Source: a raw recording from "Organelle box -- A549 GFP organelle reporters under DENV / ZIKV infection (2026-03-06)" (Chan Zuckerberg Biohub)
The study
Live A549 human lung adenocarcinoma cells, each well carrying one GFP-tagged organelle marker, were imaged in 3D every 6 h on a spinning-disk confocal in Dengue-infected, Zika-infected and two uninfected replicate wells.

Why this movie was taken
It is one field of an uninfected control well (B4), one of 17 uninfected fields with this marker, to compare with 9 Dengue and 8 Zika fields. The collection follows organelles over time with and without infection; nobody chose this field for what it shows, and it may be uneventful. Left panel: GFP-tagged ATG101, a marker for autophagosome formation sites, as a maximum projection that may not span the cells' whole depth (gamma 0.7, fixed contrast; the brightest parts can saturate). Right panel: the same field in label-free phase, one plane, reconstructed from brightfield. No virus was added to this well and no channel reports infection. Scale 0.353 µm per pixel. Only 4 frames, at 0, 6, 12 and 18 h after the first; cells can move, divide or detach unseen between them. Bleaching, drift and focus are not corrected.

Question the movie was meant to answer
In uninfected cells, what are the distribution and brightness of ATG101-GFP and the shape, number and position of the cells, and does any of this change over 18 h?

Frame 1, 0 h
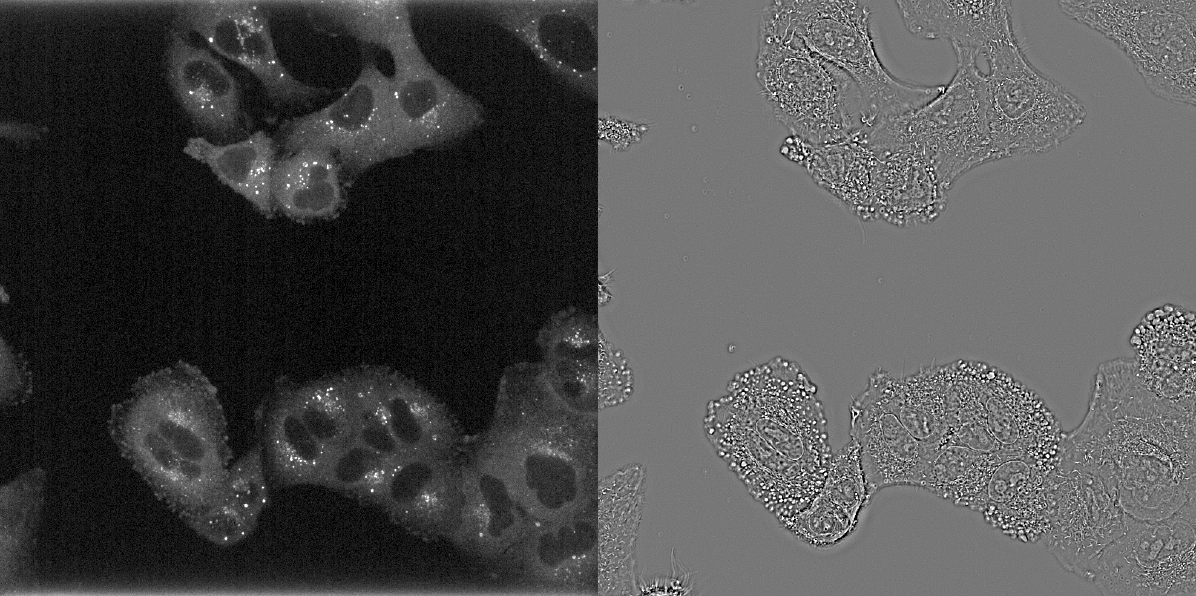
These A549 lung carcinoma cells report the start of autophagy through GFP-tagged ATG101. Other work shows that ATG101 stabilises ATG13 within the ULK1 complex (ULK1, ATG13, FIP200). Nutrient signalling through mTORC1 holds that complex in check, leaving it largely dispersed in the cytosol; when released, it gathers into puncta on or near the ER, where a phagophore forms and grows into an autophagosome. Such assemblies typically last only minutes, so frames 6 h apart sample how many sites exist, not the fate of any one. This virus-free well sets the baseline against which Dengue and Zika effects on autophagy can be judged.

At 0 h most ATG101 is dispersed through the cytoplasm and low in the nuclei, which stand out as dark ovals. Many cells also carry bright puncta, often gathered beside the nucleus, as in the adjoining pair at the lower edge of the upper island. These probably include basal initiation sites, but tagged-protein aggregates or autofluorescent lysosomes could look similar. Puncta number varies between neighbours, so cells do not share one uniform state. The cells form separate islands with open substrate to move into; several have lobed or closely paired nuclei, and some margins are covered in small round blebs or vesicles, suggesting active or stressed cell edges.

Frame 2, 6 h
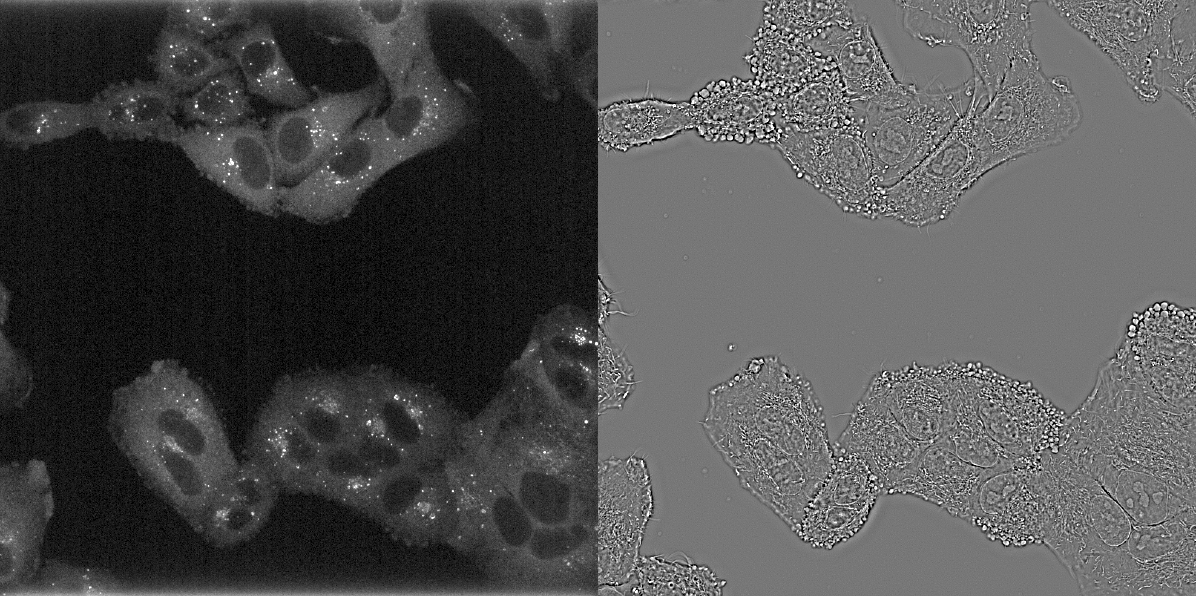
The upper island has rearranged by migration while its cells keep a similar low level of autophagosome-initiation signal. At its left a chain now runs out across formerly open substrate, ending in a cell joined by a narrow bridge. More cells occupy this island than before; entry from outside the field (a cell edge already lay at the left at 0 h) and unseen divisions could both contribute, and 6 h gaps prevent matching individuals.

ATG101 remains mostly cytoplasmic, with puncta still clustered beside nuclei and varying between neighbours. A few larger puncta look ring-shaped, as some did at 0 h; they may be ATG101 around a vesicle, but this marker alone cannot tell an autophagosome from a lysosome.

The large cell at the left end of the lower island has lost most of its surface blebs and looks flatter, with two nuclei now distinct, while cells at the upper left have become heavily blebbed. The smaller cell pressed against it keeps its blebs in the same focal plane, so a field-wide focus shift cannot be the whole explanation. Blebbing can evidently subside in a surviving cell, which weakens my suggestion of stress and favours ordinary cortical remodelling during spreading.

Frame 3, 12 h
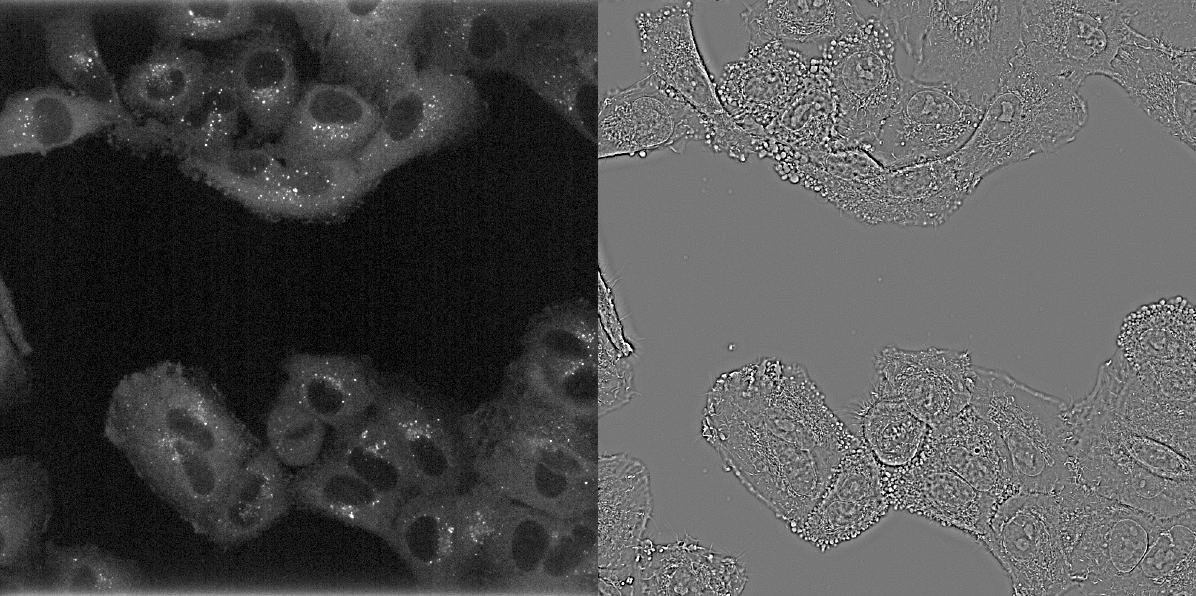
One uninfected cell in the central lower island is almost certainly in mitosis, while the cells around it keep migrating with autophagy initiation at baseline. It has rounded to about 20 µm, and a straight band roughly 10 µm by 3 µm excludes ATG101. Elsewhere the marker fills the cell evenly with no dark nucleus, as expected once the nuclear envelope has broken down and chromosomes line up at metaphase. Only a few faint puncta remain and no perinuclear cluster. Other work finds that CDK1 represses autophagosome initiation during mitosis [PMC7138195], although whether autophagy stays active then is disputed [PMC7282624]; one cell here fits the first view but cannot test it.

The rest of that island has loosened. Some cells now have clear borders, but three nuclei still share a region without visible boundaries, so close packing and multinucleation both remain possible. At the right edge a narrow spindle-shaped cell now lies across a larger one, its nucleus beside the other cell's with a thin ATG101-bearing rim between them, probably one cell crawling over another.

At the upper right, cells have spread across open substrate and joined the upper island to its neighbours. Two cells on that island's lower margin lie along it as a crescent with flattened nuclei, probably stretched by edge tension or crowding. The large cell at lower left still has two nuclei in one outline, suggesting stable binucleation, and has regained a minority of its blebs.

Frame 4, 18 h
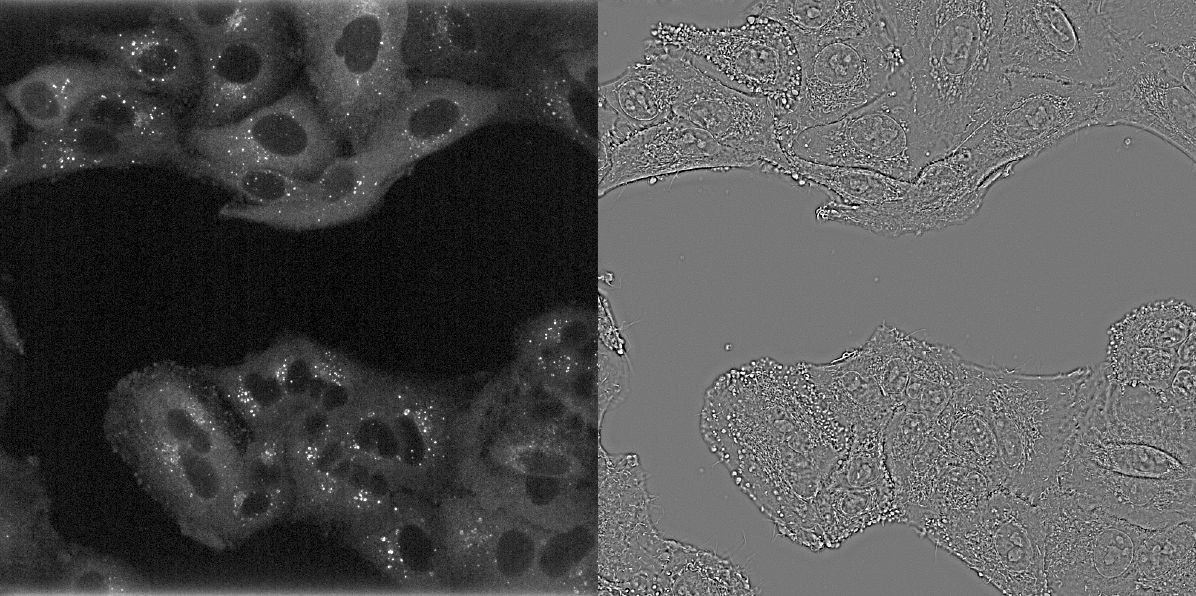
The uninfected cells continue to spread and remodel their shared edges, while ATG101 stays at baseline: diffuse in the cytoplasm, low in nuclei, with perinuclear puncta of similar brightness. Cells now cover about 54% of the field, against 35% at 0 h, yet puncta per cell area are close to their starting density and the typical cytoplasmic signal is slightly lower. That gives no sign of a field-wide rise in autophagy initiation over 18 h.

The upper island's blebbed lower-left margin has become a smooth concave arc, and a similar taut edge now spans the notch on the right of the lower island. The arc joining the upper island to its right-hand neighbours has advanced roughly 17 µm into the gap. In other epithelial sheets such edges can be drawn inward by contractile actomyosin cables [PMC4309897], so that is my guess here, with crawling as the alternative. The crescent along the upper island's margin now ends in a tapered free tip, probably a retracting or exploring process.

The rounded metaphase-like cell is gone, and it has probably divided, but its daughters cannot be identified. About ten nuclear profiles, several of them small, now crowd that island, where five and the chromosome band lay at 12 h. One ordinary division would add only one nucleus, so lobed or multiple nuclei, further divisions or overlapping cells must contribute. The spindle-shaped cell still lies across its neighbour at the right. The large binucleate cell keeps both nuclei and has regained more blebs.

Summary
ATG101 belongs to the ULK1 complex. Other work shows that nutrient signalling restrains this complex and that, when released, it gathers at the ER to start autophagosomes. Throughout these 18 h, the uninfected A549 cells kept ATG101 mostly in the cytoplasm and low in nuclei, with scattered, often perinuclear puncta that varied between neighbours. This fits low, uneven basal initiation, although aggregates or autofluorescent lysosomes may contribute.

The cells themselves changed more. By 6 h a chain of cells bridged open substrate beside the upper island. By 12 h that island had joined its neighbours at the right, a spindle-shaped cell lay across another at the right edge, and one cell of the central lower island had rounded up with a metaphase-like band excluding ATG101, no dark nucleus and almost no puncta. By 18 h that cell had gone, probably by dividing; about ten nuclear profiles, several small, crowded its island, and smooth concave arcs had replaced some ragged margins. A large cell beside this island stayed binucleate while its surface blebs receded by 6 h and partly returned by 12 and 18 h. Migration, edge remodelling and mitosis therefore proceeded without an obvious field-wide change in the autophagy marker.

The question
The movie answers partly. All four frames show diffuse cytoplasmic ATG101, dim nuclei and perinuclear puncta. Detected puncta numbered roughly 17, 17, 14 and 16 per 1,000 µm² of cell at 0, 6, 12 and 18 h, and the typical cell signal fell by only about a tenth, which spreading, bleaching or focus could explain. Cell shape and position clearly changed: cell cover rose from about 35% to 54% of the field, with bridging at 6 h, joining of islands and a crescent of flattened cells at 12 h, smooth arcs at 18 h. Visible nuclei in the upper part rose from roughly seven at 0 h to about a dozen at 18 h, but entry from outside and division cannot be separated. The 6 h gaps hide individual puncta and most cell fates, and one field cannot establish the variation between control fields or a virus effect.

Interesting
1. The metaphase-like cell at 12 h is nearly free of puncta while its neighbours carry perinuclear clusters. Other work reports that autophagosome initiation is repressed in mitosis [PMC7138195], though mitotic autophagy is disputed [PMC7282624]. High confidence in mitosis, low in the link, since it is one cell. Test with a DNA label and ATG101 imaged every minute through division.

2. About ten nuclear profiles, several small, crowd the central lower island at 18 h, more than one ordinary division would add to the five and the chromosome band of 12 h. They could be multinucleate or lobed-nucleus cells, a faulty division, further divisions or overlapping neighbours. Low confidence. Test with DNA and membrane labels imaged in 3D every 5–10 min.

3. Surface blebs receded by 6 h and partly returned by 12 and 18 h on the persistently binucleate cell. Its smaller neighbour kept blebs in the same plane, which argues against focus alone and suggests reversible cortical remodelling in a surviving cell. Moderate confidence in the change, low in its cause. Test with a membrane marker, a myosin inhibitor and a cell-death dye.

4. Puncta differ between neighbours in every frame, and some look ring-shaped. Cells may differ in initiation or turnover, or in reporter level and aggregation. High confidence in the variation, low in its meaning. Test with minute-scale imaging, FIP200, LC3 and LAMP1 labels, ULK1 or VPS34 inhibition, and untagged cells for autofluorescence.

